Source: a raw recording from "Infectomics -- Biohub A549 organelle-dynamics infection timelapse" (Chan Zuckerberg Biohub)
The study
Live A549 human lung adenocarcinoma cells carrying fluorescent reporters are filmed by combined label-free and light-sheet microscopy, with or without virus. With this marker the archive has 16 fields of Zika virus at MOI 5 (well B3) and 4 uninfected fields (well A3).

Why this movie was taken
It is one field of well B3, Zika virus at MOI 5, from a collection made to follow organelles during infection; it was not chosen for what it shows. Left: fluorescence, green = TOMM20 (mitochondria; inferred, as the archive labels the well G3BP1), magenta = pAL17, a viral infection reporter. The record does not explain pAL17; in general, flavivirus sensors of this kind are anchored in the endoplasmic reticulum and are designed to move to the nucleus when cut by the viral protease. Right: label-free phase, same field, one plane. 67 frames, 30 min apart, from 3 h to 36 h after infection (start time as read from the archive); 0.227 µm per pixel. Fluorescence is a projection that may miss part of the cell depth, shown at gamma 0.7 with fixed contrast; bright parts can saturate. Bleaching, drift and focus are uncorrected. Fields of one well may overlap.

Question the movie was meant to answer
Do the reporter's distribution, the mitochondria and the cells' appearance change over time after virus addition, and if so when and in which cells?

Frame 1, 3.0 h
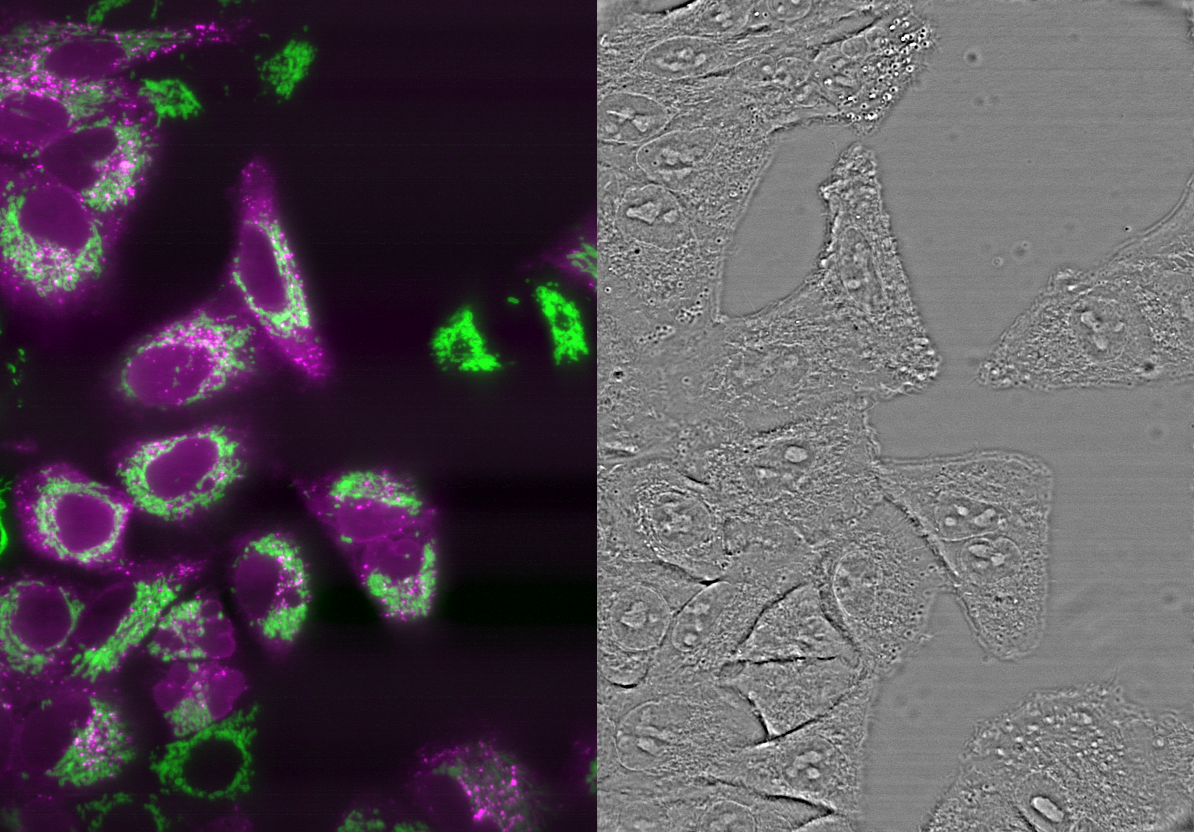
A549 cells are flat, epithelial-like lung carcinoma cells, and here they hold together in islands beside bare substrate. TOMM20 (inferred) marks the mitochondrial outer membrane. Zika virus enters by endocytosis, and its RNA is translated at the endoplasmic reticulum into a polyprotein that the viral NS2B-NS3 protease helps to cut. The ER then becomes remodelled into replication sites. If pAL17 works like other flavivirus sensors, that protease would release it from the ER to enter the nucleus, so the movie can test which cells build up protease activity, when, and what happens to their mitochondria.

At 3 h the cells look healthy: in phase they are spread, with smooth nuclear outlines and distinct nucleoli, and their mitochondria form dense threads and short rods around the nucleus. pAL17 lies diffusely in the cytoplasm and in puncta among the mitochondria, perhaps lysosomes or reporter aggregates. It already gives a moderate, even signal over many nuclei. Protease is probably scarce this early, so this is more likely baseline: uncut reporter above or below the nucleus in the projection, or some leakage. Infection should therefore be judged by a rise within each cell. Several cells show mitochondria but little or no pAL17, so the reporter could miss infection in them.

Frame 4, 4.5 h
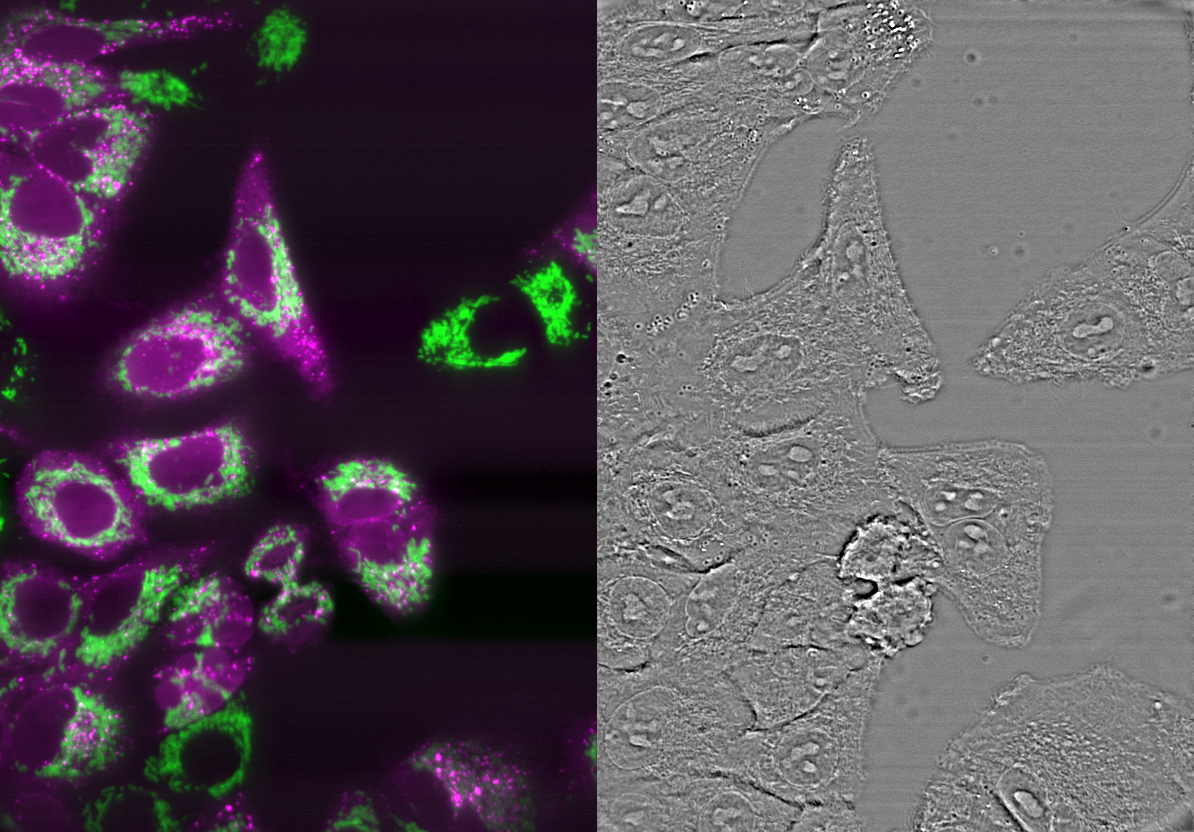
One cell at the island's edge goes through mitosis, so whatever virus it has taken up has not stopped its cycle. It retracts by 3.5 h, is a smooth sphere at 4 h, and by 4.5 h is pinched in two by a cleavage furrow, with blebbing daughters that look like normal cytokinesis rather than death. Its TOMM20-marked mitochondria break into short pieces around the cortex and are shared between both daughters, probably through the fission typical of mitosis.

The dividing cell's nuclear pAL17 fades by 3.5 h, while its puncta persist and pass to both daughters. The nuclear envelope was probably becoming permeable, letting reporter disperse, which favours some soluble nuclear baseline over only overlying ER, although rounding also alters the projection. Nuclear pAL17 returning to these daughters would therefore not by itself mean protease activity.

The other cells show no clear nuclear rise and keep dense mitochondrial networks and distinct nucleoli, so there is no visible sign of infection yet.

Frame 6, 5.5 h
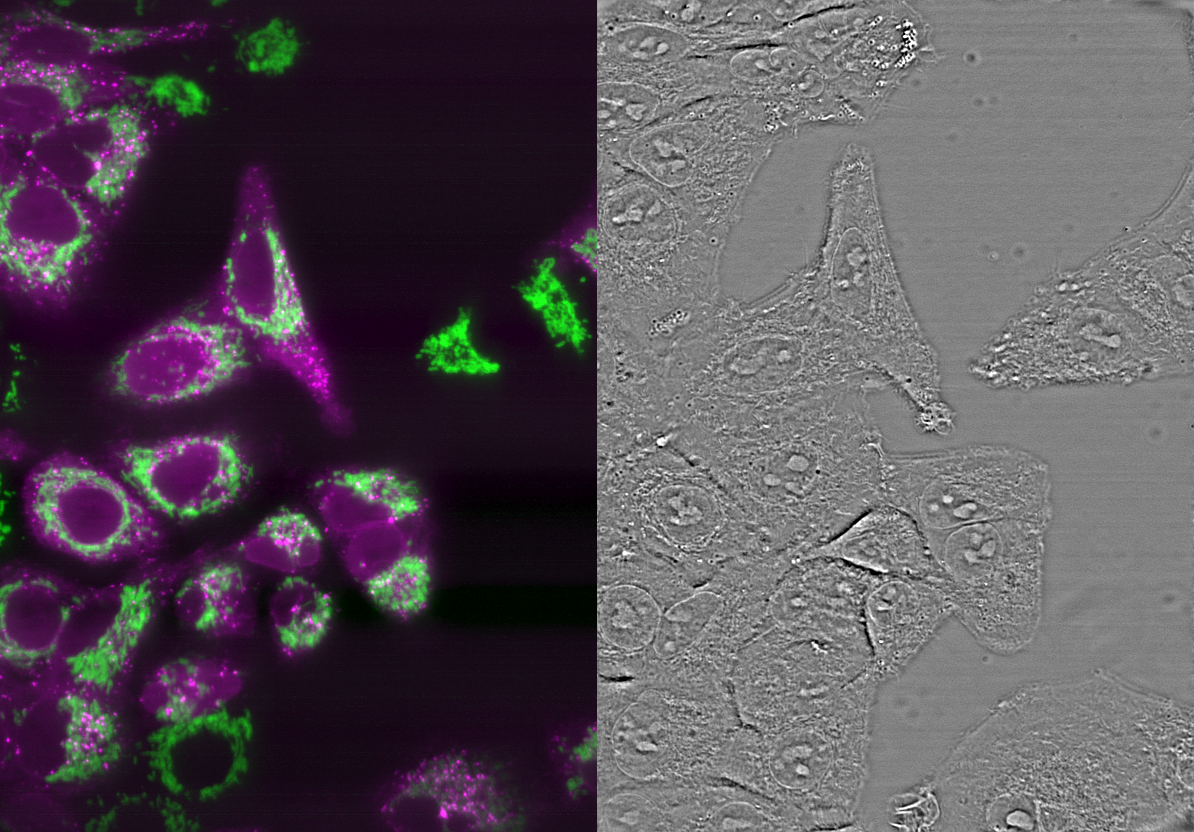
The division finishes and both daughters go back to interphase. They separate and begin to flatten by 5 h, and by 5.5 h they have spread back against the island, one with a clear nuclear outline and nucleolus in phase. Their TOMM20-marked mitochondria, cortical at cleavage, now gather mainly on one side of each cell, probably as microtubules reorganise from a spindle to an interphase array. A smooth pAL17 signal beside the mitochondria in one daughter may be its re-forming nucleus taking up reporter again; the other's remains weak. As argued earlier, recovery after mitosis would not in itself indicate viral protease.

Two neighbours pressed together, perhaps sisters from an earlier division, draw their mitochondria into tighter clusters away from their shared border. In a cell with no visible pAL17, a perinuclear crescent of mitochondria becomes a compact wedge as its surface roughens in phase. This could be motility or partial retraction; it is not specific to infection.

Non-dividing cells show no clear nuclear pAL17 rise.

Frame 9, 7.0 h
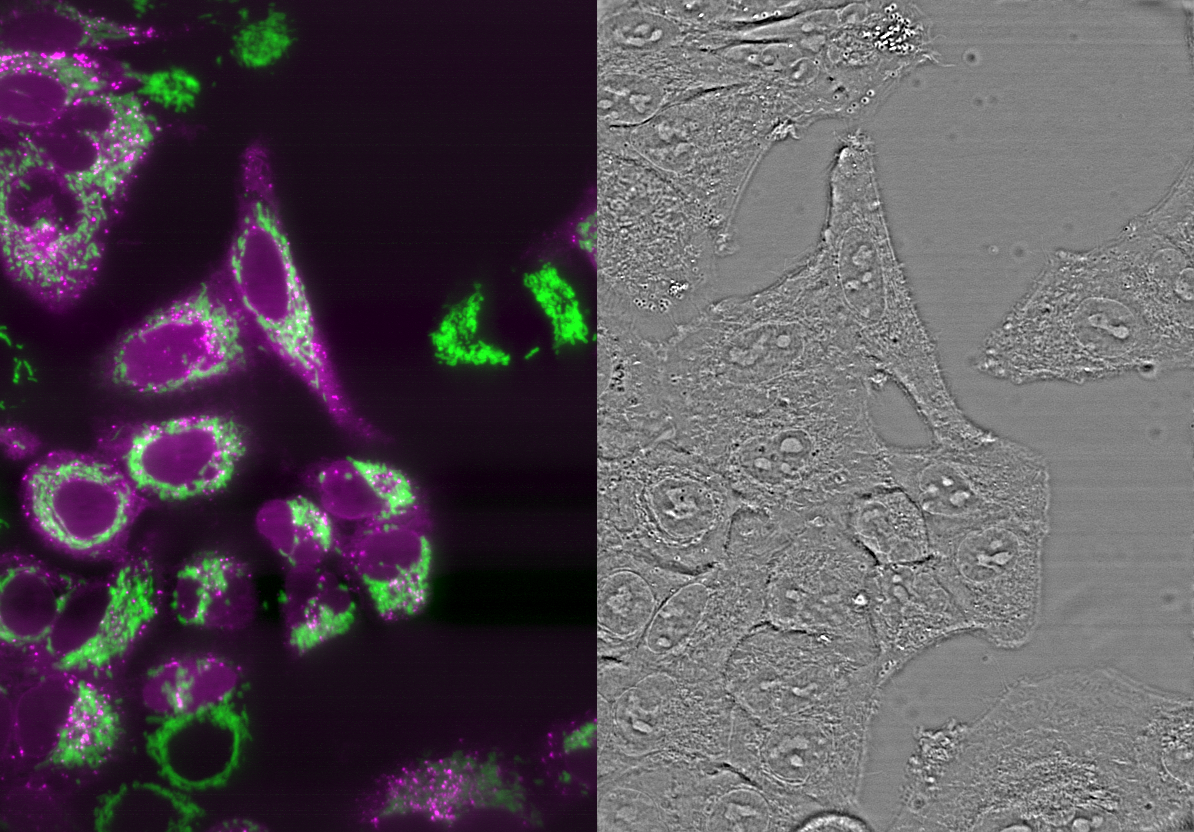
The cells are mainly moving, remaking contacts and dividing, and non-dividing cells show no nuclear pAL17 rise. The elongated cell roughens briefly at 6 h, then extends its tail until it meets the neighbouring pair by 7 h. Thread-like TOMM20-marked mitochondria run further into the tail, probably along microtubules.

In the cell lacking visible pAL17, the mitochondrial wedge reopens into a crescent around the nucleus, so its compaction was reversible and fits motility better than injury.

The likely daughters diverge. One withdraws a process and becomes compact, its smooth nuclear pAL17 lying in two adjoining lobes; the other flattens and stays dim. Reporter recovery after mitosis is therefore uneven, and a nucleus can be lobed from the moment it re-forms.

In the upper island, one cell probably enters mitosis between 6.5 and 7 h. Its nuclear outline and nucleoli, sharp in phase at 6.5 h, are gone half an hour later, and its nuclear pAL17 shrinks to an indented patch as mitochondria and puncta press in. Loss of nucleoli and nuclear boundary together fits nuclear-envelope breakdown better than viral ER remodelling, which would leave the nucleus visible.

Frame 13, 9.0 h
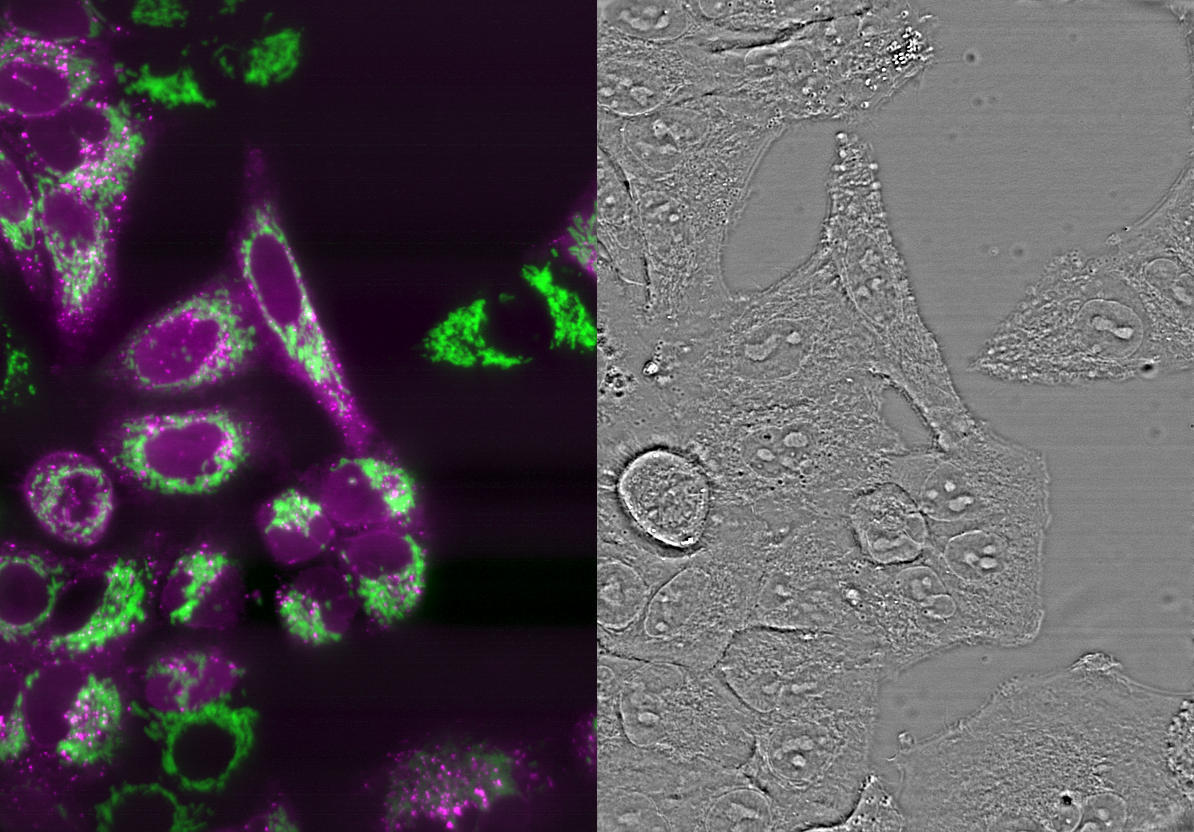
The island is still proliferating, and another cell now enters mitosis. At its left side, a cell that kept a smooth nuclear pAL17 disc through 8.5 h is a sphere at 9 h. The disc is gone, pAL17 is spread through the cell, and TOMM20-marked mitochondria form a broken ring. Loss within one frame fits nuclear-envelope breakdown and again favours a soluble nuclear pool.

The upper-island cell goes on through mitosis. It pulls in at 7.5 h, leaving retraction fibres, and from 8 h two elongated cells lie side by side there, probably its daughters, though no cleavage is caught. By 9 h both have nuclear pAL17, still weaker than their cytoplasm, consistent with re-import after division.

The earlier compact daughter stays compact, its mitochondria shifting around its nucleus. Non-dividing cells keep their mitochondrial networks and show no convincing nuclear pAL17 rise, so protease activity remains undetected.

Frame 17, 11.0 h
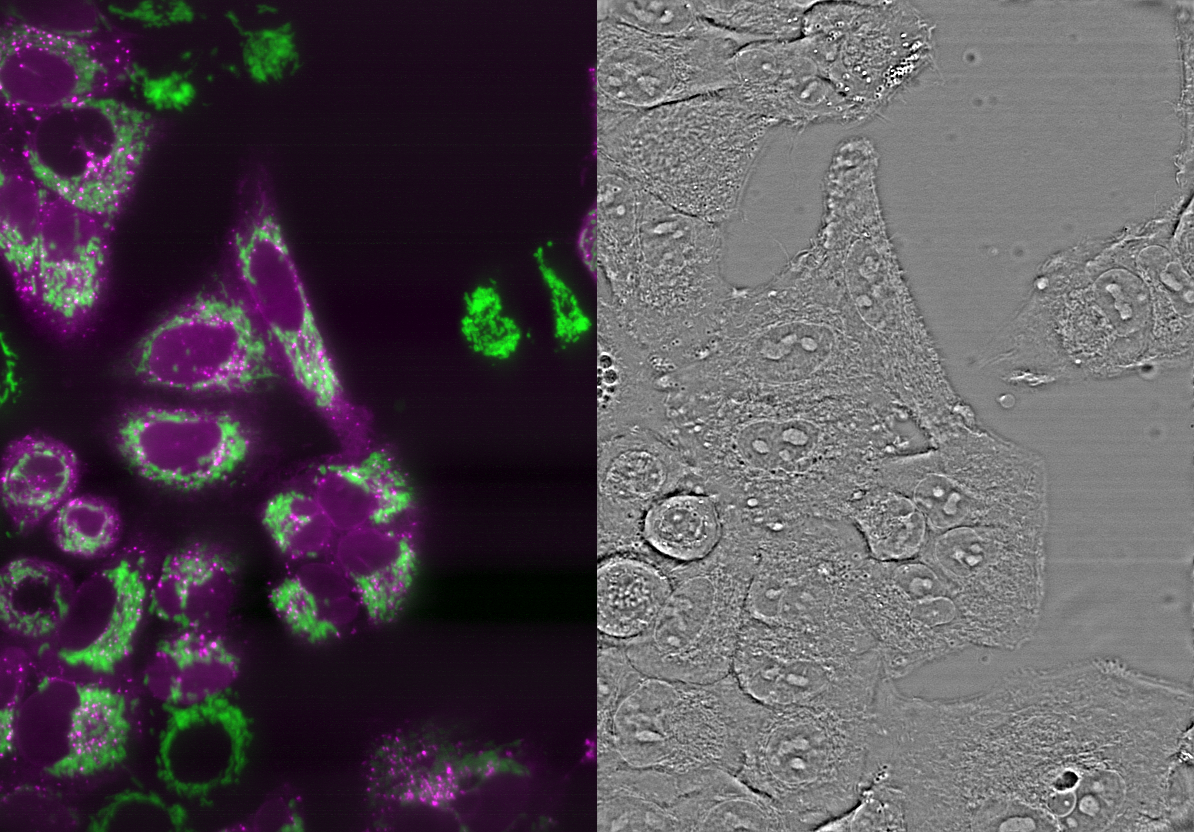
The island keeps dividing, and this mitosis gives the clearest view so far of where pAL17 goes. The rounded cell is still a sphere at 9.5 h and has become two round daughters by 10 h. Their TOMM20-marked mitochondria first fill most of each cell. A smooth pAL17 disc then appears inside a mitochondrial ring in one daughter at 10.5 h, and in both by 11 h, while one begins to flatten. Return within about an hour of cleavage fits nuclear re-import of an existing soluble pool, with no need for new protease activity.

Just below them, another cell rounds up between 10.5 and 11 h. Its nuclear outline is lost and mitochondria move into the former nuclear area, so it is probably entering mitosis.

The cell lacking visible pAL17 withdraws its tip, leaving fibres behind, as its mitochondria compact again; this repeat fits motility. Non-dividing cells still show no convincing nuclear pAL17 rise.

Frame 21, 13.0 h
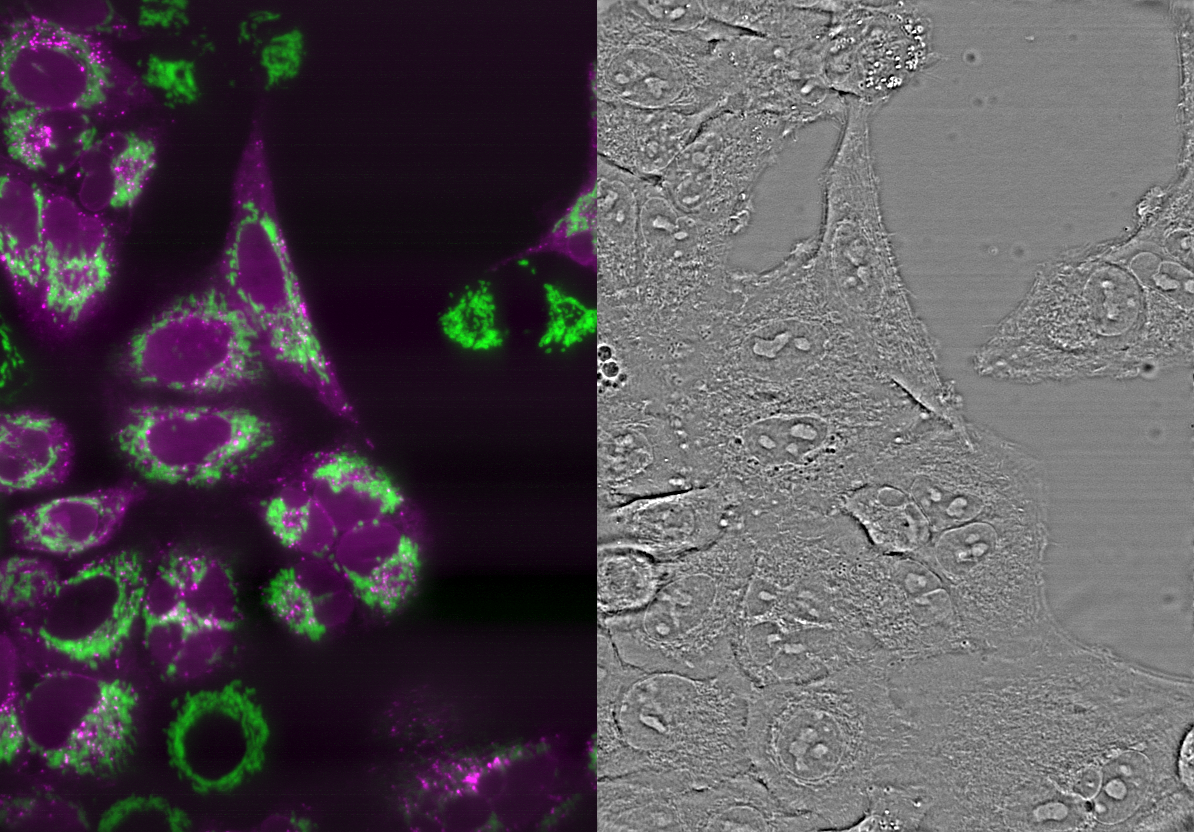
The island is still dividing and closing its gaps, with no clear sign yet of protease activity. In the upper island, one cell has a dim nuclear pAL17 area at 11 h, with no clear nucleus in phase. It rounds on retraction fibres by 11.5 h, its TOMM20-marked mitochondria broken into short pieces, and becomes two cells by 12.5 h. A smooth pAL17 disc is clear in one by 13 h, again fitting re-import after mitosis.

The earlier left-hand daughters flatten, and one becomes spindle-shaped with nuclear pAL17. The cell that rounded below them stays round through 13 h with no visible cleavage. This is longer than its neighbours took, so it may be delayed in mitosis, though the cause is unclear.

The elongated cell sends a pAL17-filled tip to the upper island while most of its mitochondria stay near the nucleus, and spreading cells close the notch in the lower island. Non-dividing cells keep their mitochondrial networks. In the right-hand pair, which has not been seen to divide, nuclear pAL17 creeps from about 0.7 to 0.85 of the cytoplasmic level. That is a possible first hint of cleavage, but too small to separate from baseline.

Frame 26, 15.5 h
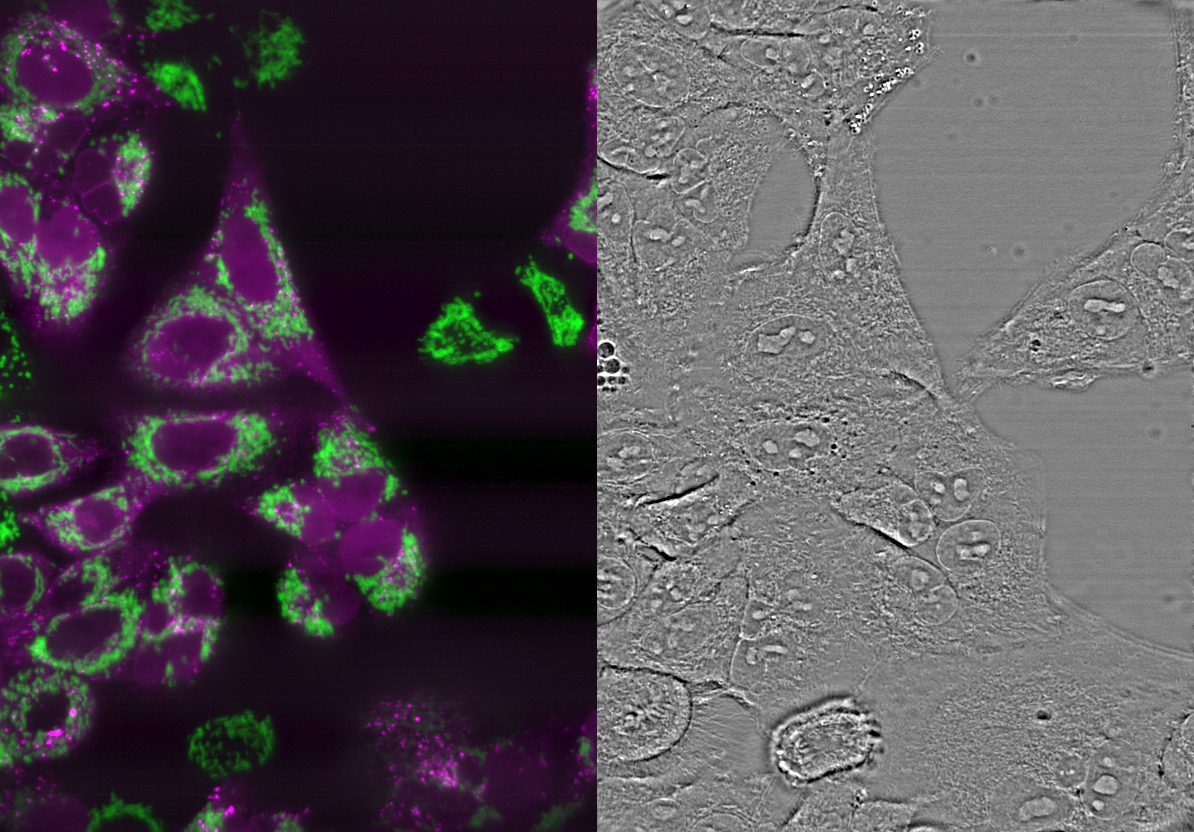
Some cells now shift pAL17 from cytoplasm to nucleus, as expected if viral protease is cutting it from the ER. In the right-hand pair, neither seen to divide, the nuclear signal draws level with the cytoplasm by about 14 h and is 1.3-1.5 times as bright by 15.5 h, while the cytoplasm dims and the brighter rim around each nucleus fades. The elongated cell reaches parity near 15 h. The central pair's nuclei dim instead, so neither bleaching nor a field-wide focus change explains this. A similar reporter in dengue-infected cells began moving at about 8 h and did not move in mock cells (PMC9640912).

The island also keeps proliferating. A cell lacking visible pAL17 retracts at 14.5 h, is a sphere by 15 h and elongates with blebs by 15.5 h, which fits anaphase. In its left-hand neighbour, the nuclear pAL17 disc is lost by 15 h as the cell rounds, again consistent with nuclear-envelope breakdown. The cell that seemed delayed has become two round bodies by 13.5 h, so its mitosis was slow but completed.

The motile cell lacking visible pAL17 reaches the main island by 14.5 h, bridging the gap.

